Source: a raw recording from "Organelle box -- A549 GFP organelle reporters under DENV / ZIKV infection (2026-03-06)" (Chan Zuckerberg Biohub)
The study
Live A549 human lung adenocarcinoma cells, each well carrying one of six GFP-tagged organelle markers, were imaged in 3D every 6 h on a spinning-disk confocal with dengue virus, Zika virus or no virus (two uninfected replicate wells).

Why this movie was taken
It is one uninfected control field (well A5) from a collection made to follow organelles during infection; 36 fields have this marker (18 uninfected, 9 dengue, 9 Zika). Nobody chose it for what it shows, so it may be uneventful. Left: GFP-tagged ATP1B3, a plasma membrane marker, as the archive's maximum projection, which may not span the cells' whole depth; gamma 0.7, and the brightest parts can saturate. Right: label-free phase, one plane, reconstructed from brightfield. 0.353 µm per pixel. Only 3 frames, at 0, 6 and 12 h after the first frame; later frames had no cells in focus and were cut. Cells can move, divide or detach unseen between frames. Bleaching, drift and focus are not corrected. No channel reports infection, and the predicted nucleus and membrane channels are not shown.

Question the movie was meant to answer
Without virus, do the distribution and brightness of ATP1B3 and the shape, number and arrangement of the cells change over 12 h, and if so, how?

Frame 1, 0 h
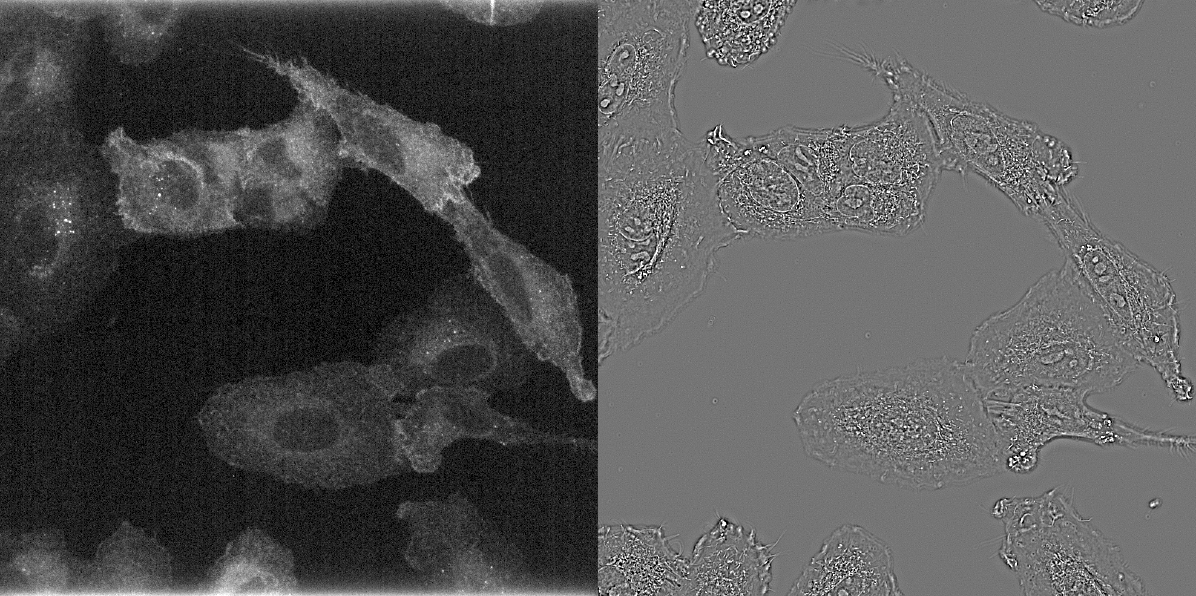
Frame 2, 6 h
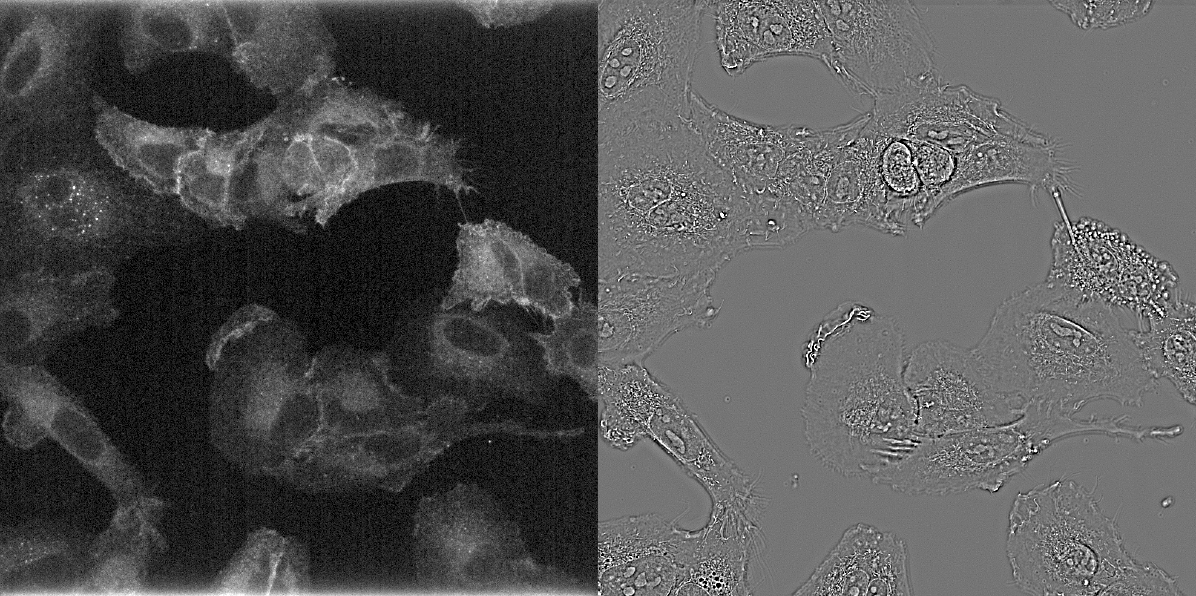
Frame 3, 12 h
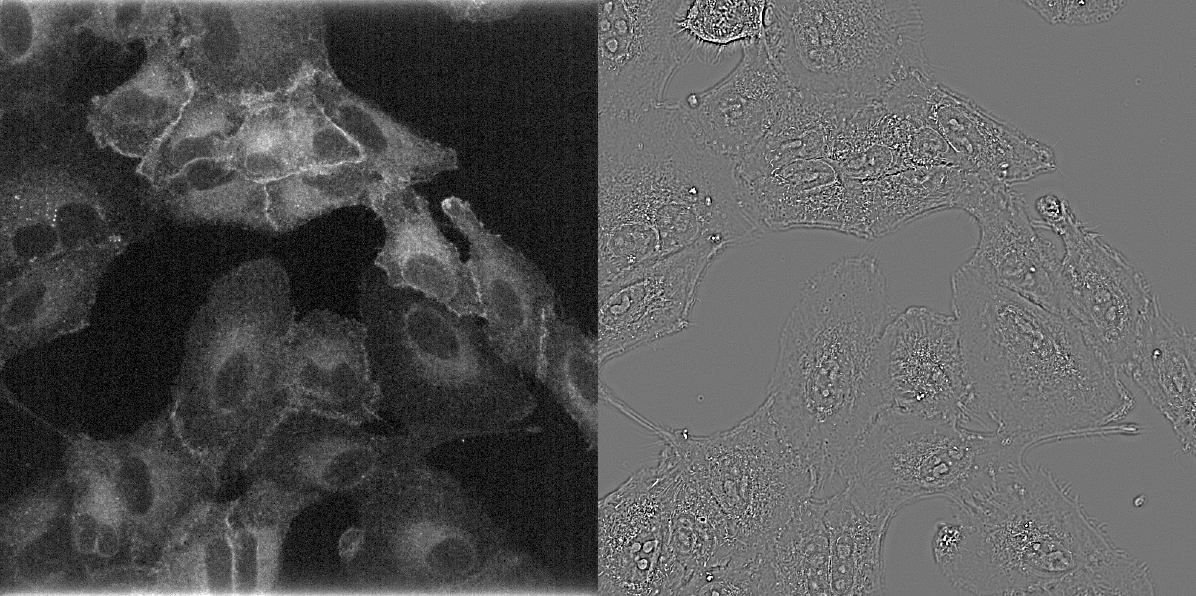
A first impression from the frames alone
Two nuclei may share one ATP1B3-outlined territory where a pair was separated by a line 6 h earlier. At 6 h a straight ATP1B3 line splits two rounded, phase-dense cells. At 12 h two dim nuclear areas lie at nearly the same place inside one bright ATP1B3 outline. A juxtanuclear bright patch lies nearby, and I see no clear line between the nuclei. The notes take this as daughters that respread. The frames also allow late regression of cytokinesis, fusion, or a boundary that became slanted and faint in the projection. If the boundary was truly lost, this could be one route to the paired-nuclei cells seen elsewhere in the field. Identity across the 6 h gap is assumed.

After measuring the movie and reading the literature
No visible line between two likely sister nuclei
In one pair of cells that seem to have just divided, a bright membrane line seen at 6 h has no visible counterpart between two nuclei at about the same place at 12 h, but without tracking or the 3D images we cannot say whether the cells merged, kept a faint border, or are different cells.

The tests that would decide this, a membrane in the z-stack or predicted channel at 12 h and tracking across the 6 h gap, could not be run. The claim rests on 1 pair in 1 movie.

Two daughters pressed together after division share a straight plasma-membrane line. Such a pair is present at 6 h: two rounded, phase-dense cells with an ATP1B3 line about 49 units above its flanks. That they are sisters is inferred from shape; the division was not filmed.

At 12 h two nuclei lie at about the same place. Strong lines run below both and to the right of one, but the left and top are patchy, so a single closed territory is not established. Between them no line rises above texture: ridge strength 11.3, near the middle of 241 comparable boxes in five movies, against 18.6-30.5 in boxes holding known borders of this frame.

How much does absence mean? Inserted sharp lines of 50 units were visible at every position tried, and broad ones of 40 units at a coarser scale; sharp lines of 40 or less were missed at some positions. Borders measured here have 41-102 units. A full-length border of usual strength is therefore disfavoured, and this counts against my favoured reading. A weaker or partial border is not excluded. The maximum projection can create such a loss by stacking bright cytoplasm over it: bright GFP covers part of the left nucleus as outlined in phase, displacing its dark area by about 6 µm with aligned panels. But a neighbouring nucleus, N5, also fits poorly, so this is suggestive only.

Against merging, 0 of 5 other movies gave a clear repeat, and the one pair I could follow, of three examined, kept its line. One pair is weak evidence. Likely binucleate cells exist from the first frame of uninfected2_4, with nuclei close together; here they stand about 21 µm apart.

The record reports none of this and has no paper. The nearest paper I opened, PMC5355243, tracked bridges between daughters regressing after hours to give binucleate cells, and found binucleation after 0.92% and 7.19% of untreated divisions in two other lines. I found no value for A549. Nothing but the cell line and marker would be new.

The missing line is real in the projection; its cause is untested. My judgement is an unseen weak border at about 55%, different cells at 22% and regression at 15%.

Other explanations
Percentages are judgements.
1. N3 and N4 are not both the 6 h daughters (about 22%). For: about seven nuclei at both times by eye, large rearrangement, no tracking. Against: same place, rounder shape than several neighbours. Test needed: tracking; cannot be run.
2. Late furrow regression making a binucleate cell (about 15%). For: no line, and a usual full-length border is disfavoured; regression after hours is documented. Against: 0 of 5 other movies gave a case; nuclei about 60 px (21 µm) apart centre to centre, unlike the close pair in uninfected2_4; in untreated cells of two other lines 0.92% and 7.19% of divisions became binucleate. Test needed: z-stack or membrane channel; not available.
3. Fusion of unrelated cells (about 2%). No evidence for it; no virus in this well.
4. Display, saturation or focus artefact as the main cause (about 3%). Against: strong lines elsewhere in the same frame, 19 saturated pixels in frame 3, zero panel offset. A local focus effect is not excluded.
The remaining 3% is for causes not considered.

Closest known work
Nearest, PMC5355243 (passages read): live imaging of human bronchial epithelial and mesothelial cells; cytoplasmic bridges regress and sisters become one binucleate cell, after bridge stages of about 165 and 354 min in treated cells; untreated binucleation 0.92% and 7.19%. Same: the proposed outcome and time scale. Different: not A549, asbestos-treated, regression actually tracked. What would be left as new: only that it happened in an untreated ATP1B3-tagged A549 pair, which is not shown.
PMC12217976 (passages read): persistent chromatin bridges can end in furrow regression and binucleate progeny. Same mechanism; perturbed cells, no ATP1B3.
PMC5192180 (passages read): DLD1 cells scored by time-lapse for failed cytokinesis; 4.07% binucleate with wild-type Aurora B. Different line and perturbation.
PMC5438690 (passages read): cytokinesis failure and binucleates in spheroids and 2D cultures of three lines. Different system.
PMC4910772 (passages read): nanotubes trapped in the contractile ring give binucleates in MDA-435. Different cause and line.
PMC11755469 (search abstract only): two neighbouring mononucleate cells can be mistaken for one binucleate cell, the same pitfall as here.

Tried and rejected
A single ridge path through a wide box picked the rim of nucleus N4 as the 'border', so the box was narrowed. The first inserted-line test used that wide box and one position; a check repeats it with ten positions and tilts, four widths and two scales, and it showed that broad lines of 40 units would be seen, so my first wording that a slanted border would simply be lost was too strong. Random boxes overlap and include real borders, so percentiles are a rough guide. A ridge stub at about (290,95-125) does not continue above texture. A panel offset was tested as the cause of N3's mismatch and is zero. Nuclear outlines are hand-drawn. Tracking, the z-stack and predicted channels were not possible.

